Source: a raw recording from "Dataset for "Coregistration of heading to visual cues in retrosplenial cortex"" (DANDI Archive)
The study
The authors image calcium activity in posterior dysgranular retrosplenial cortex of awake, head-fixed mice in a round, air-floated chamber with visual cues on its wall. They record local excitatory neurons, or axons from the anterodorsal thalamus or higher visual areas, to ask how this cortex aligns the sense of heading with visual landmarks.

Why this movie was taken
It is one of many recordings, not chosen for what it shows. Male mouse SKKS092 (file genotype: TITL-GCaMP6s, AAV-Syn-GCaMP6s in the anterodorsal nucleus); two-photon imaging of axons from that nucleus, where stray cell bodies or dendrites may also be labelled. Brightening reports calcium rises. A motor turns wall and floor about 20 degrees per second from heading 155; full turns end at 18.7, 36.8 and 54.9 s. The stars-and-bars pattern repeats every 180 degrees; cue positions are not recorded. First rotation block, lit according to the protocol. Left: fluorescence, fixed contrast. Right: dF/F against each pixel's 25th percentile, -18.9% (black) to +105.2% (white). 150 frames, 0-59.6 s, four raw frames averaged each, timed at 10 frames/s (file states about 20); 1.82 µm pixels. Sideways motion is corrected; focus shifts and bleaching are not.

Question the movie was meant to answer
Does activity in these axons vary with heading relative to the chamber, and if so, how?

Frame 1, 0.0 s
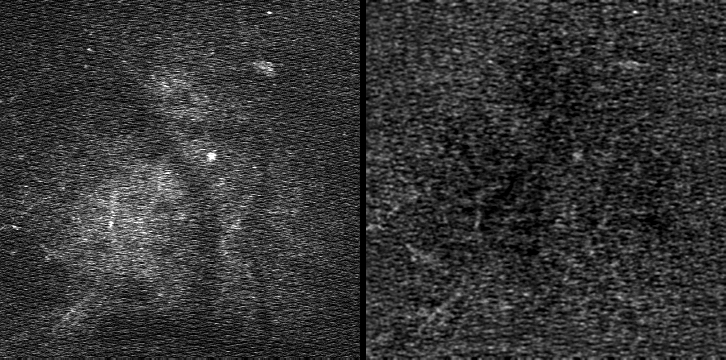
Thalamic head-direction axons are the intended subject here. Anterodorsal neurons send them into retrosplenial cortex, where their boutons release glutamate onto local cells and dendrites. In other work, many anterodorsal neurons fire strongly around one preferred heading, driven by vestibular signals through the mammillary bodies and anchored by landmarks. Spikes open calcium channels in axons and boutons, and GCaMP6s reports that calcium with a decay of around a second, so the signal lags and smears firing. As the chamber turns around the fixed head, landmarks sweep past without vestibular rotation. A heading-tuned axon should brighten once per turn, whereas one following the repeating pattern alone could brighten twice.

At heading 155, the labelled neuropil is mostly quiet: a diffuse haze, probably unresolved fine axons, sits near or below its baseline over much of the central field. A short, thin process left of centre and oblique fibres toward the lower left stand modestly above baseline, suggesting slightly raised calcium. The compact brightest body is only weakly elevated, so its brightness mostly reflects label or resting fluorescence; it could be a varicosity cluster or stray labelled structure. Dark bands through the haze are probably vessel shadows. One frame cannot establish tuning.

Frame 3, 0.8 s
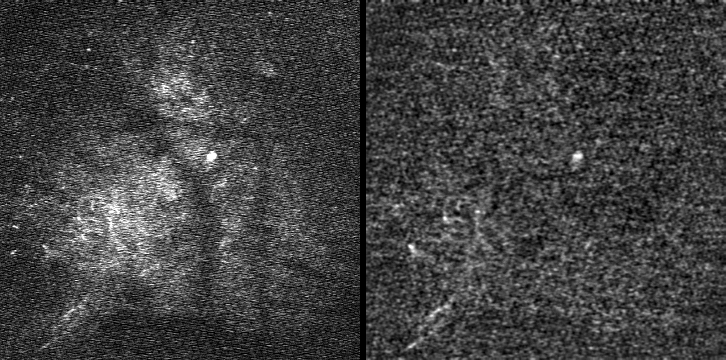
Calcium is probably rising in a subset of processes as rotation begins, though a focus change accounts for some of what brightens. The oblique fibre bundle at lower left climbs through 0.4 s and stays raised, and two or three nearby puncta, possibly boutons, stand out from the haze. The compact body rises faster in the second half of the interval, so it is not just static label as it first seemed. Spike-driven calcium entry could do this within 0.8 s, given GCaMP6s's slow rise.

The diffuse neuropil also lifts broadly, while the patch at upper right, present at 0.4 s, has nearly vanished and a thin fibre appears at upper left. That mixture suggests the plane shifted, perhaps because the mouse braced or moved as the chamber started, so the compact body's gain may be partly focal. Heading has changed by at most about 16 degrees, so arousal, movement and heading cannot yet be separated. Recurrence at this heading near 18.7 s would be the test.

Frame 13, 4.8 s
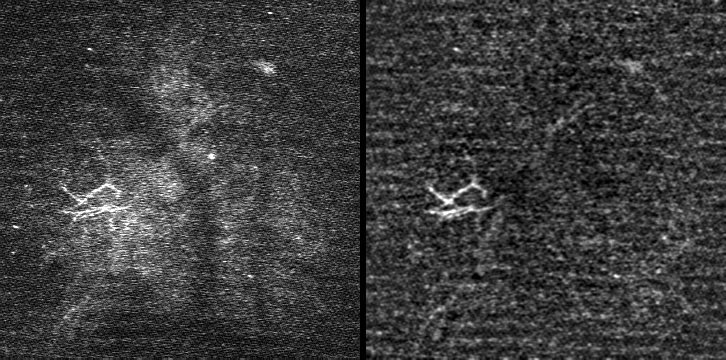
A branched arbor at left centre has become strongly active: absent at 2.8 s, it appears by 3.6 s, is brighter at 4.0 s and is still bright at 4.8 s. Its branches rise together while most nearby neuropil does not, as expected if spikes from one neuron invade all its branches and admit calcium. The beading at 3.6 s suggests an axon with boutons, though overlapping axons or a stray dendrite remain possible. Staying bright for over a second could mean continued firing or slow GCaMP6s decay.

The compact body and haze have meanwhile dimmed. The lower-left fibres fade to about half by 2.8 s and further by 3.6 s, but one is faintly back from 4.4 s. A faint oblique process near upper centre and the upper-right patch strengthen, so focal drift probably contributes, perhaps to the arbor's appearance too.

The chamber has turned roughly 50-70 degrees at onset. Heading tuning predicts a return near 21-22 s; following the repeated pattern would add one near 12-13 s.

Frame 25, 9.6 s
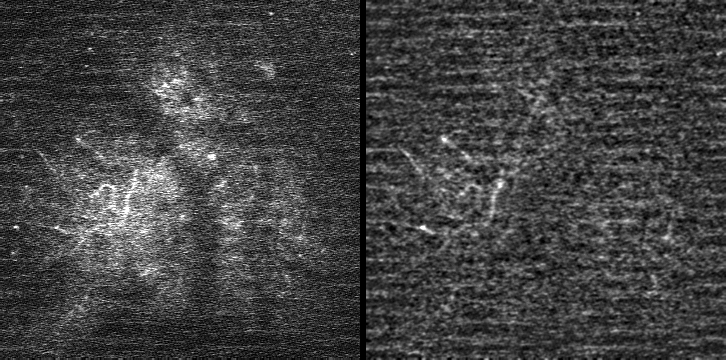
The branched arbor's calcium is falling back toward baseline, and a different set of processes then lights up. The arbor keeps about half its peak signal at 5.6 s and a third at 6.8 s, lingers faintly through 7.2 s and is gone by 8.0 s, a graded fall expected if firing slowed and GCaMP6s calcium cleared. The lower-left fibres stay raised at 5.6 s, then fade. By 8.0-8.8 s nearly all resolved processes are quiet.

At 9.6 s, beaded and curved processes near the old arbor, with oblique fibres to its left, brighten within 0.8 s. The beads suggest axons with boutons taking in calcium, perhaps from several neurons. However, the haze also lifts and the upper-right patch weakens, the combination seen at 0.8 s, so a shift in plane, probably from movement, may be revealing some of them.

The chamber is about half a turn from its start, so the wall pattern has come round again. Heading tuning predicts this set near 28 s; pattern-following adds 18-19 s.

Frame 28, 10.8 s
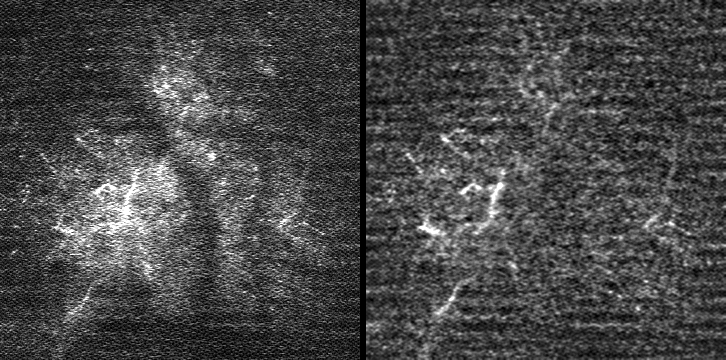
Activity is building in the set that lit at 9.6 s and spreading to further processes, probably as several thalamic axons fire in succession. The beaded near-vertical process and its hooked neighbour keep brightening in place through 10.8 s. A faint curved link from the vertical process toward the bright varicosity at its left emerges by 10.0 s, so these may be branches of one axon filling with calcium together. A sustained climb over more than a second suits summed spikes with slow GCaMP6s better than a single plane shift, strengthening the calcium reading. Still, the upper-right patch keeps fading, so focus may contribute.

The lower-left fibre joins at 10.0 s and is strong by 10.4 s; a branched process on the right appears only at 10.8 s. These staggered onsets argue against one global arousal signal. Lower-left fibres also rose near 0.8 s, half a turn earlier, hinting at pattern-following, but their elevation at 5.6 s weakens that.

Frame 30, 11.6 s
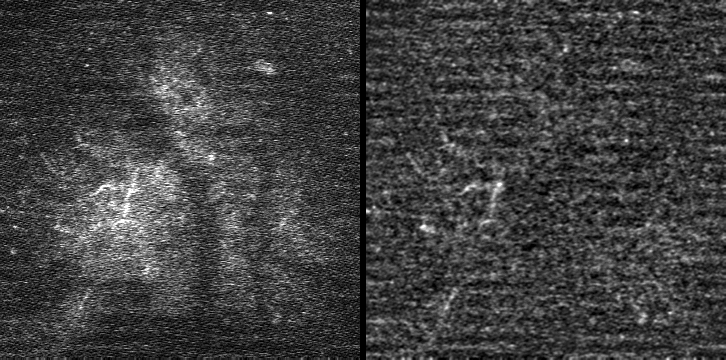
The active thalamic processes are losing signal together, partly through calcium clearance after firing slows and partly, I suspect, because the imaging plane slips back. The near-vertical process and its hooked neighbour dim but keep their outlines to 11.6 s, a graded fall that GCaMP6s decay could produce. At 11.2 s the hook visibly joins the top of the vertical process, and the curved link again runs from its base toward the left varicosity. This strengthens the case for branches of one axon, though crossing fibres remain possible.

The branched process on the right, by contrast, is nearly gone by 11.2 s, faster than GCaMP6s decay would easily allow. The haze dims while the upper-right patch returns, reversing the changes seen from 9.6 s. That process's late onset is therefore weaker evidence for staggered firing than I suggested. With focus probably contributing to both rise and fall, this episode's width cannot be read as a tuning width; recurrence near 28-29 s still matters.

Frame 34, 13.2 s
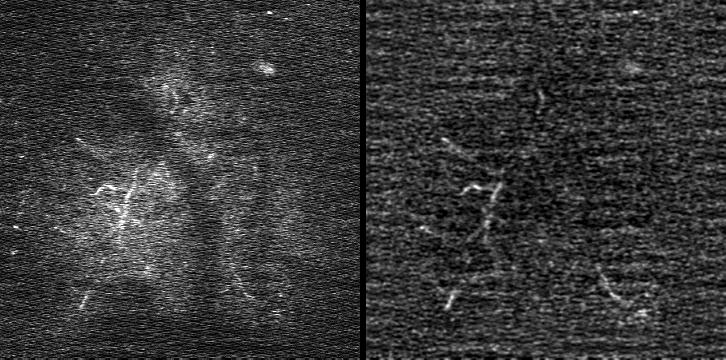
The thalamic processes that seemed to be winding down regain calcium, so the dip at 11.6 s was a pause in the episode, not its end. The hook and near-vertical process brighten again by 12.0 s, stay strong to 12.8 s and ease by 13.2 s. They remain joined and change together, supporting a single branching axon. The oblique process toward the upper left and the left varicosity, both lit since 9.6 s, rebound at 12.0 s and ease by 13.2 s, so several processes dipped and recovered together, through shared input or a brief shift in plane. A lower-right fibre is new at 12.0 s.

Resolved processes gain contrast while the haze dims and the upper-right patch strengthens, so rising haze cannot explain this brightening. Depth still matters: the curved basal link disappears and a forked lower end comes into view, leaving the varicosity's connection uncertain.

This is the window pattern-following predicted for the 3.6-4.8 s arbor. Only a short segment under the hook overlaps that arbor, and its other branches stay dark, so it has not clearly returned.

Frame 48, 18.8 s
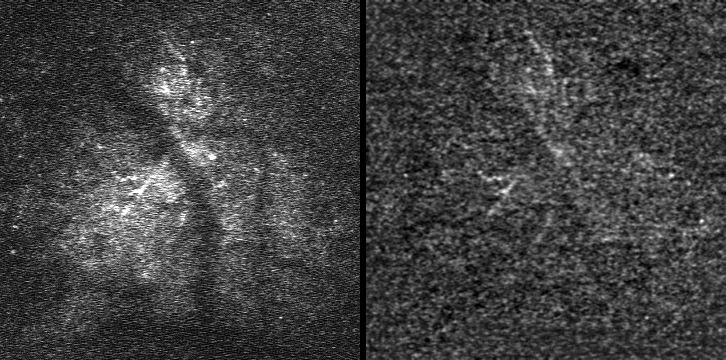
Thalamic axon activity passes from one set of processes to another as the first turn finishes. The hook loses its signal by 14.0 s; the vertical process and lower-right fibre outlast it and fade by 16.0-16.8 s, probably as firing stops and calcium clears at different times in different axons. A branched process at upper centre meanwhile emerges at 15.2 s, brightens through 16.8 s and is faint by 18.0 s. The upper-right patch persists through 18.4 s, so a calcium transient is more likely than a large plane shift. I noted no matching episode half a turn earlier, which favours heading over the repeated pattern; a return near 34-35 s would support it.

From 17.6 s a short forked process lights up at left centre, shaped differently from the hook and vertical process, so it does not confirm their predicted half-turn repeat. At 18.8 s the haze lifts and the patch vanishes, as near 0.8 and 9.6 s. This roughly half-turn spacing makes me suspect rotation-linked movement or focus, though pattern-driven neuropil activity could contribute.

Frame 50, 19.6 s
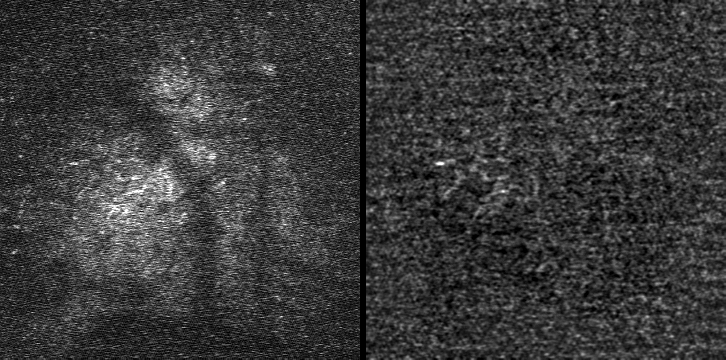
The labelled thalamic processes lose signal as the second turn begins, through calcium clearance, a change of plane or both. The forked process at left centre drops by about a third between 18.8 and 19.2 s and is near half its peak by 19.6 s, a pace GCaMP6s decay could allow. The long fibre at upper centre nearly vanishes in the same step, the haze dims and the upper-right patch returns, so depth probably hastens the change.

By 19.6 s faint curved and oblique processes emerge around left centre, with a compact spot farther left. This may be calcium starting to rise in other axons, but the signal is weak.

The lower-left fibres and compact body, raised near 0.8 s, show no clear return at this heading. That weakens a heading explanation for their early rise, though a different plane could hide them. The surrounding tissue does not closely resemble that at 4.8 s either, so the patch alone is a poor guide to whether the earlier arbor will be in view for its 21-22 s test.

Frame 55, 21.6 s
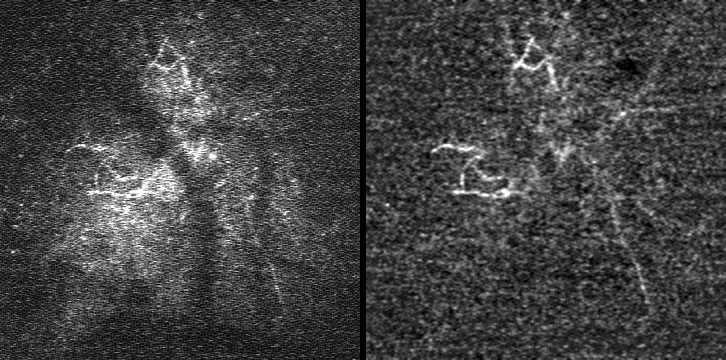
A branched set of labelled processes at left centre becomes strongly active, but it is not the arbor that lit one turn ago. The small left-centre fork stays weakly raised through 20.8 s; by 21.2 s an upper branch, a looping link and a straight lower process appear around it, and they sharpen at 21.6 s, as expected if spikes load connected branches with calcium. The upper-right patch is still present at 21.2 s, so this onset is probably not just a plane shift. By 21.6 s the patch has vanished and long fibres on the right run toward a bright spot near the compact body, so focus may exaggerate the later gain.

Onset comes about 17.6 s after the 3.6 s episode, close to one turn, yet the two arbors take different courses and barely overlap. The timing fits heading tuning but the neurites do not, so this is not a recurrence. The earlier arbor stays dark, though the plane differs and could hide it.

A looped process at upper centre and a lower-right fibre rise alongside, suggesting several axons, shared arousal or converging dendrites. This lower-right fibre lies beside the one lit near 12.4 s, so it does not support pattern-following.

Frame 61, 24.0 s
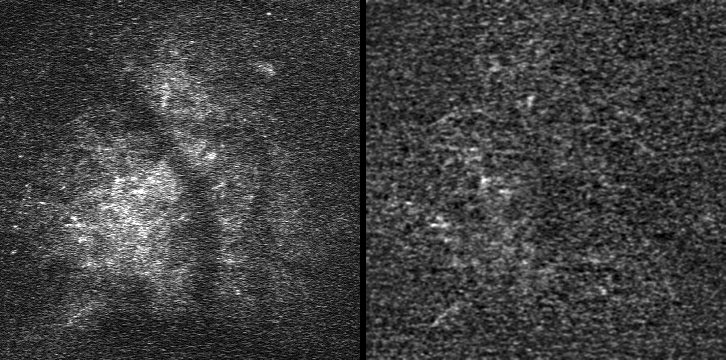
The branching arbor's calcium peaks around 22.0 s and then decays, as expected once spiking stops and GCaMP6s calcium clears. Its branches stay bright through 22.4 s, weaken at 22.8 s, fragment by 23.2 s and leave only a few puncta by 23.6-24.0 s, possibly boutons still holding calcium, though the small left-centre fork lit before the arbor also remains there. The looped process and lower-right fibre weaken from 22.4 s, just as the upper-right patch begins to return, so a plane shift probably hastens their loss. The loop's faint outline nevertheless lasts to 23.2 s, favouring some true decay. This brief, roughly 2 s episode could reflect firing over a limited heading range, but with no earlier episode in the same neurites and a changing plane it cannot be read as tuning.

Puncta farther left emerge at 22.8 s and are strong from 23.2 s, while a short lower-left fibre is visible at 23.2 and 24.0 s. It runs beside, not along, the lower-left fibre raised at 5.6 s, so it is not a one-turn repeat.

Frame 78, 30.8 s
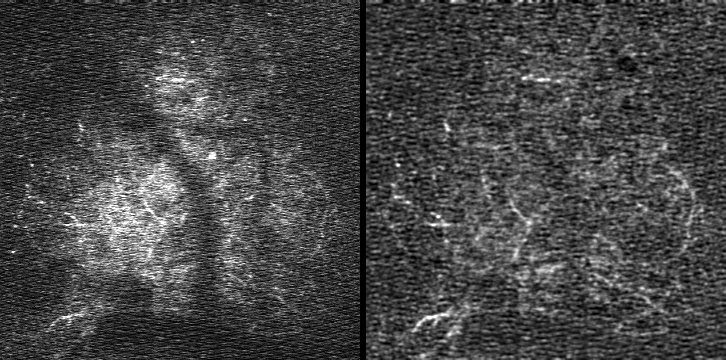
A second group of labelled processes loads with calcium and empties, beside far-left puncta that stay raised much longer. The puncta, up since about 23 s, and a lower-left fibre are still strong at 28.0 s. A long fibre from the left margin, a short one above it and a near-vertical process below join by 25.6 s, stay strong to 28 s and fade by 29.6 s. The upper-right patch persists through this, and the gradual decay suits GCaMP6s clearance better than a plane shift. A bent upper-centre process is bright from 27.6 to 28.8 s; a straight horizontal one lies close by from 30.0 s.

One turn earlier, around 7-10 s, I noted no such group, which argues against reliable heading tuning unless it was then out of focus. Nor is the hook back near 28-29 s; at 29.6 s almost everything is quiet.

The puncta recover by 30.8 s, when a forked central process, a curved right-hand fibre and lower-left fibres appear as the patch vanishes and haze lifts. Some may be active, but depth probably exposes many. These lower-left fibres are not the one raised near 0.8 and 10.4 s, so they do not bear on pattern-following.

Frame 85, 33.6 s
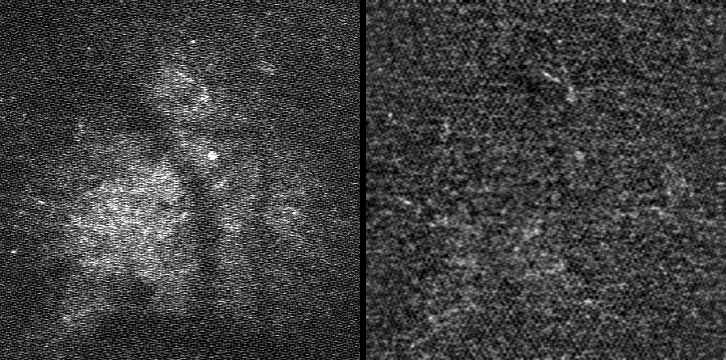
The central and lower-left processes go quiet after a crowded episode that probably mixes calcium entry with movement through depth. The central fork at 30.8 s is replaced by differently shaped oblique and near-vertical segments by 32.0 s, and a short horizontal process below them is bright only from 31.6 to 32.4 s. Spikes would brighten fixed branches, so these changing outlines suggest the plane is sliding through different axons. The lower-left fibres keep their form through 32.0 s, then largely fade by 32.8 s while the upper-right patch is still weak, so some of their loss may be true calcium clearance.

Around 32.4 s a beaded far-left process and a central punctum brighten while the compact body is also bright, the same set that was up near 1 s. That is about 1.7 turns earlier, so a return of the plane explains it better than heading.

At 33.6 s a bent upper-centre process lights up. It retraces the one bright at 27.6-28.8 s, only about 100 degrees of rotation earlier, and does not match the branched process of 15.2-16.8 s, so that process's predicted 34-35 s return is not supported.

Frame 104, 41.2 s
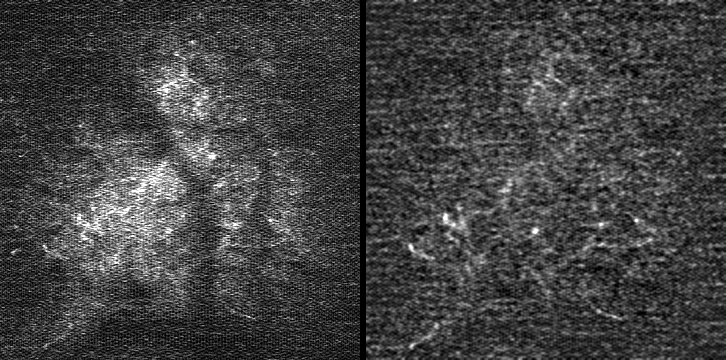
Thalamic axon activity seems to pass from upper centre to the right-hand neuropil, but the changing plane limits which transients can be trusted. The horizontal upper-centre process of 30-31 s is very bright from 34.0 to 35.6 s and nearly gone by 36.8 s, with a near-vertical right-hand fibre strong alongside at 34.4-35.6 s. At 35.6 s the haze lifts and the upper-right patch goes dark, so depth contributes.

A right-hand branching process emerges at 36.0-36.4 s, is strong to 38.8 s and fades gradually to about 40.8 s, as calcium clearance would produce.

The left-centre fork of 17.6-24 s returns briefly at 35.2-36.0 s, close to one turn after its onset, but is brighter again from 38.0 to 40.8 s, so heading alone does not set its timing. The 3.6-4.8 s arbor is not reproduced near 39-40 s. The bent upper-centre process recurs at 40.0-40.8 s, about a third of a turn after 33.6 s.

At 41.2 s beaded far-left processes, lower-left fibres and a central punctum are bright. They are the set seen near 1, 32.4 and 36.0 s, not the far-left puncta of 23-33 s, and that spacing fits a returning plane better than heading.

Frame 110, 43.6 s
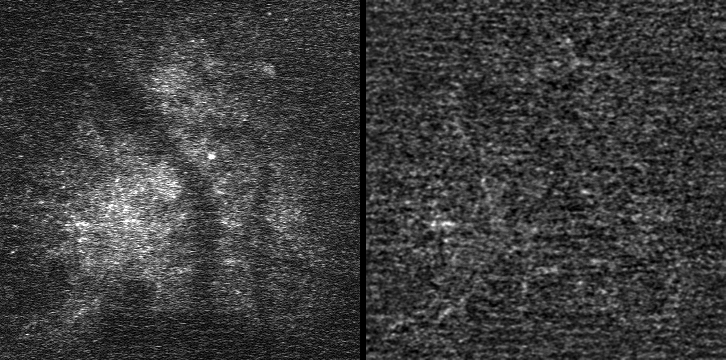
Most of the thalamic processes lit at 41.2 s lose their signal, partly by calcium clearance and partly because the imaging plane moves back. A near-vertical process at left, up since about 40 s, and the central punctum fade gradually from 41.6 to 42.8 s, as clearing calcium might produce. A curved right-hand fibre is clear only at 41.6 s, too briefly for a typical GCaMP6s transient, so depth probably exposed and then hid it. The punctum and near-vertical process also rose together near 1, 32.4 and 36 s, so a plane that keeps returning to them is a likely part of their rise. The upper-right patch partly recovers by 42.8 s as they fade.

At 43.2-43.6 s a short row of far-left puncta brightens, and lower-left fibres faintly recover. These are the puncta that first rose at about 23 s, so their onset returns roughly 20 s later, near but longer than one turn. They had stayed raised to about 33 s, over half a turn, and no such group was noted near 7 s, so this is weak heading evidence. Heading tuning predicts the long left-margin fibre and its neighbours near 44-46 s.

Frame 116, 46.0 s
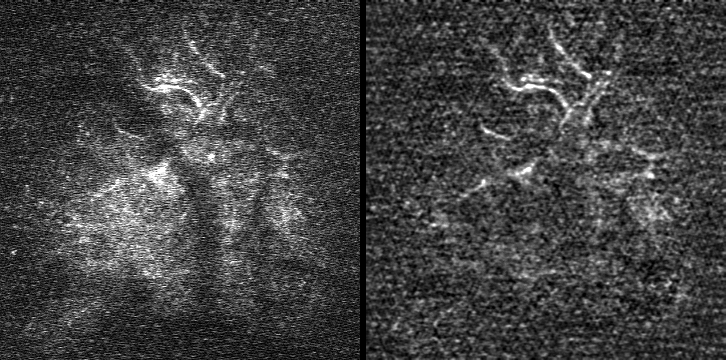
Calcium appears to jump in a branching set of processes at upper centre, while the far-left group begins to wind down. The far-left puncta and lower-left fibres hold their signal from 44.0 to 45.6 s and weaken by 46.0 s. The puncta were also up at this heading one turn earlier, but they then stayed raised over half a turn and the surrounding tissue looks alike at the two times. The long left-margin fibre predicted for 44-46 s does not appear, so support for heading tuning is only slight.

The upper-centre processes go from nearly nothing at 45.2 s to strong at 45.6 s. A burst invading connected branches could do this, and the main curved process holds its shape to 46.0 s. Yet a parallel segment and a separate short process to the lower left join at 46.0 s, so a depth shift may contribute. Their smooth, converging form leaves a stray dendrite possible.

One turn earlier, at 27.6-28.8 s, a bent process was bright at upper centre, but it follows a different course, so heading tuning is not supported here.

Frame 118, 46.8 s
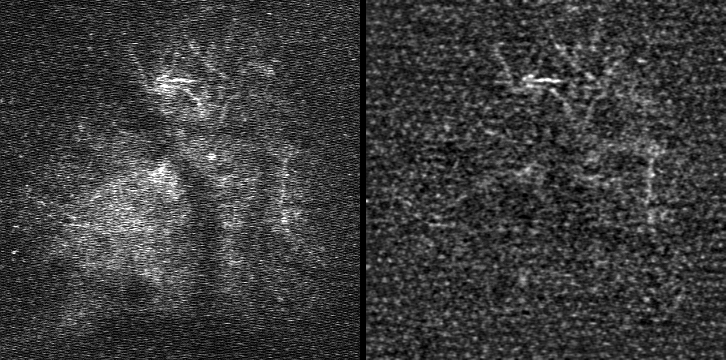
Calcium stays high in one short horizontal process at upper centre while its neighbours lose signal, so the connected-looking set at 46.0 s is probably several neurites rather than one neuron's branches. The horizontal segment strengthens at 46.4 s and remains strong at 46.8 s, while the curved process just below it fades to fragments. An oblique process with a bright swelling left of centre loses about half its signal within 0.4 s, faster than GCaMP6s usually clears. The plane is therefore probably sliding through depth, though the horizontal process may also be active. My single-burst reading at 45.6 s now looks weaker.

The horizontal process is the one bright at 30-31 and 34.0-36.4 s, and not the bent process of 28.4 s one turn earlier. A near-vertical right-hand fibre lit at 46.0-46.8 s likewise retraces the fibre of 34.4-35.6 s. Both therefore return together after about 12 s, two-thirds of a turn. That fits neither a full-turn nor a half-turn rhythm; a plane coming back to the same depth, or input shared by both, is more likely.

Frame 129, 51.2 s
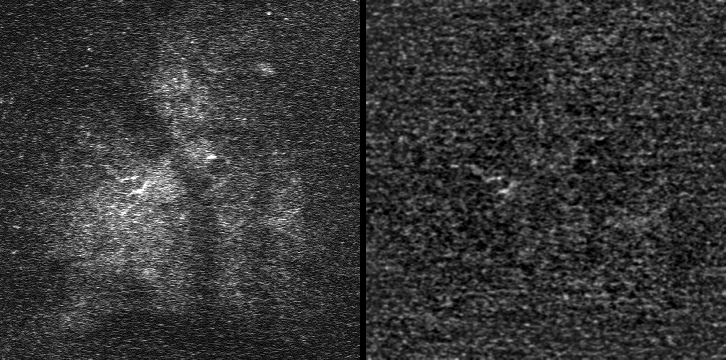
Calcium drains from the upper-centre axons, and after a quiet spell a small left-centre process loads. The horizontal process falls from strong to moderate by 47.6 s, leaves a faint trace at 48.4 s and is gone by 48.8 s. That stepwise decline fits GCaMP6s clearance after firing stops, strengthening the case that it was active. The right-hand fibre is nearly lost by 47.6 s as the upper-right patch recovers, so depth probably helped to expose it.

A faint far-left fibre shows briefly at 47.6-48.0 s. At 49.6 s a short lower-left fibre brightens and fades by 50.4 s. A weak spot at left centre grows into two short oblique segments by 51.2 s. These retrace the fork seen from 17.6 s and again at 38.0-40.8 s, so probably the same one or two axons are involved.

The spacing from 38.0 s is about two-thirds of a turn, fitting neither a full nor a half turn, and the quiet tissue around them looks alike at all three times. A returning plane therefore explains the fork's visibility at least as well as heading. The hook is not seen near 46-50 s, which gives it no heading support either.

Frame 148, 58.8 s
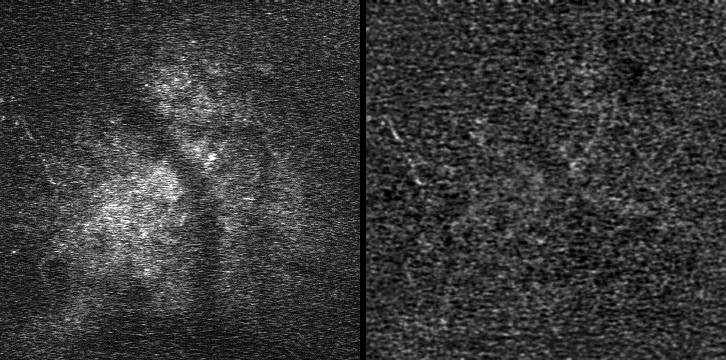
Calcium seems to jump across many labelled processes after a quiet spell, then most lose their signal. The small left-centre segments shrink to one spot by 52.4 s and are gone by 53.6 s, a fading that calcium clearance could produce. Almost everything is quiet at 55.2 s, yet by 55.6 s curved left-centre processes, a short upper-centre one and long oblique fibres are bright together, and they stay so to 56.8 s. Many run toward the centre, so shared input, arousal or one neuron's stray dendrites are possible. Keeping their outlines for over a second favours real calcium. By 57.6 s most have vanished and differently shaped right-hand fibres replace them, so movement through depth probably contributes.

A far-left fibre emerges by 52.4 s, peaks near 53 s, dips at 54.4-55.2 s, recovers at 55.6 s and remains through 58.8 s, even as the upper-right patch vanishes. Together these span over 120 degrees, arguing against narrow heading tuning if calcium explains them.

The branched upper-centre process of 15.2-16.8 s, due two turns on near 51.4-53 s, does not appear, and neither left-centre arbor is reproduced near 57-58 s.

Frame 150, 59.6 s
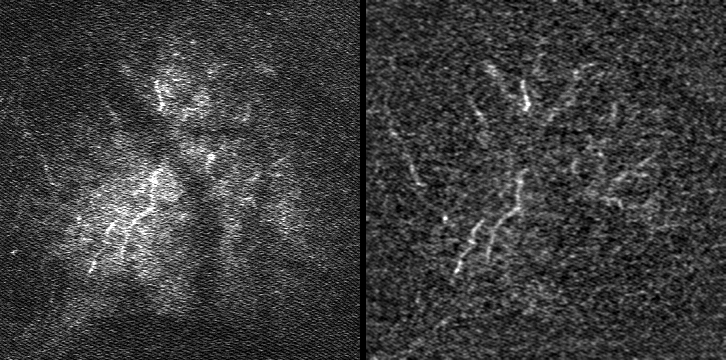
Many labelled processes gain signal at once as the recording ends, probably through calcium entry combined with another slip in depth. At 59.2 s the haze lifts and the upper-right patch is dark. By 59.6 s the haze has lost contrast, the patch faintly returns, and a long kinked process, an oblique neighbour and a short upper-centre segment are bright. Fainter processes surround them, several pointing toward the centre. A synchronous burst could load them all, and their smooth, radiating form keeps stray dendrites plausible, but a single frame cannot show a transient's rise or decay. The far-left fibre dims slightly but persists, again arguing against narrow tuning.

If rotation continued steadily, this follows 41.6 s by one turn. The near-vertical process bright then runs apart from the kinked one, so the main processes are not a repeat, although a few far-left puncta are common to both times. Activity clearly varies during this block, and several processes come back, but at spacings of a third, two-thirds, one or nearly two turns. Returning depth explains that at least as well as heading, so the block does not establish heading tuning.

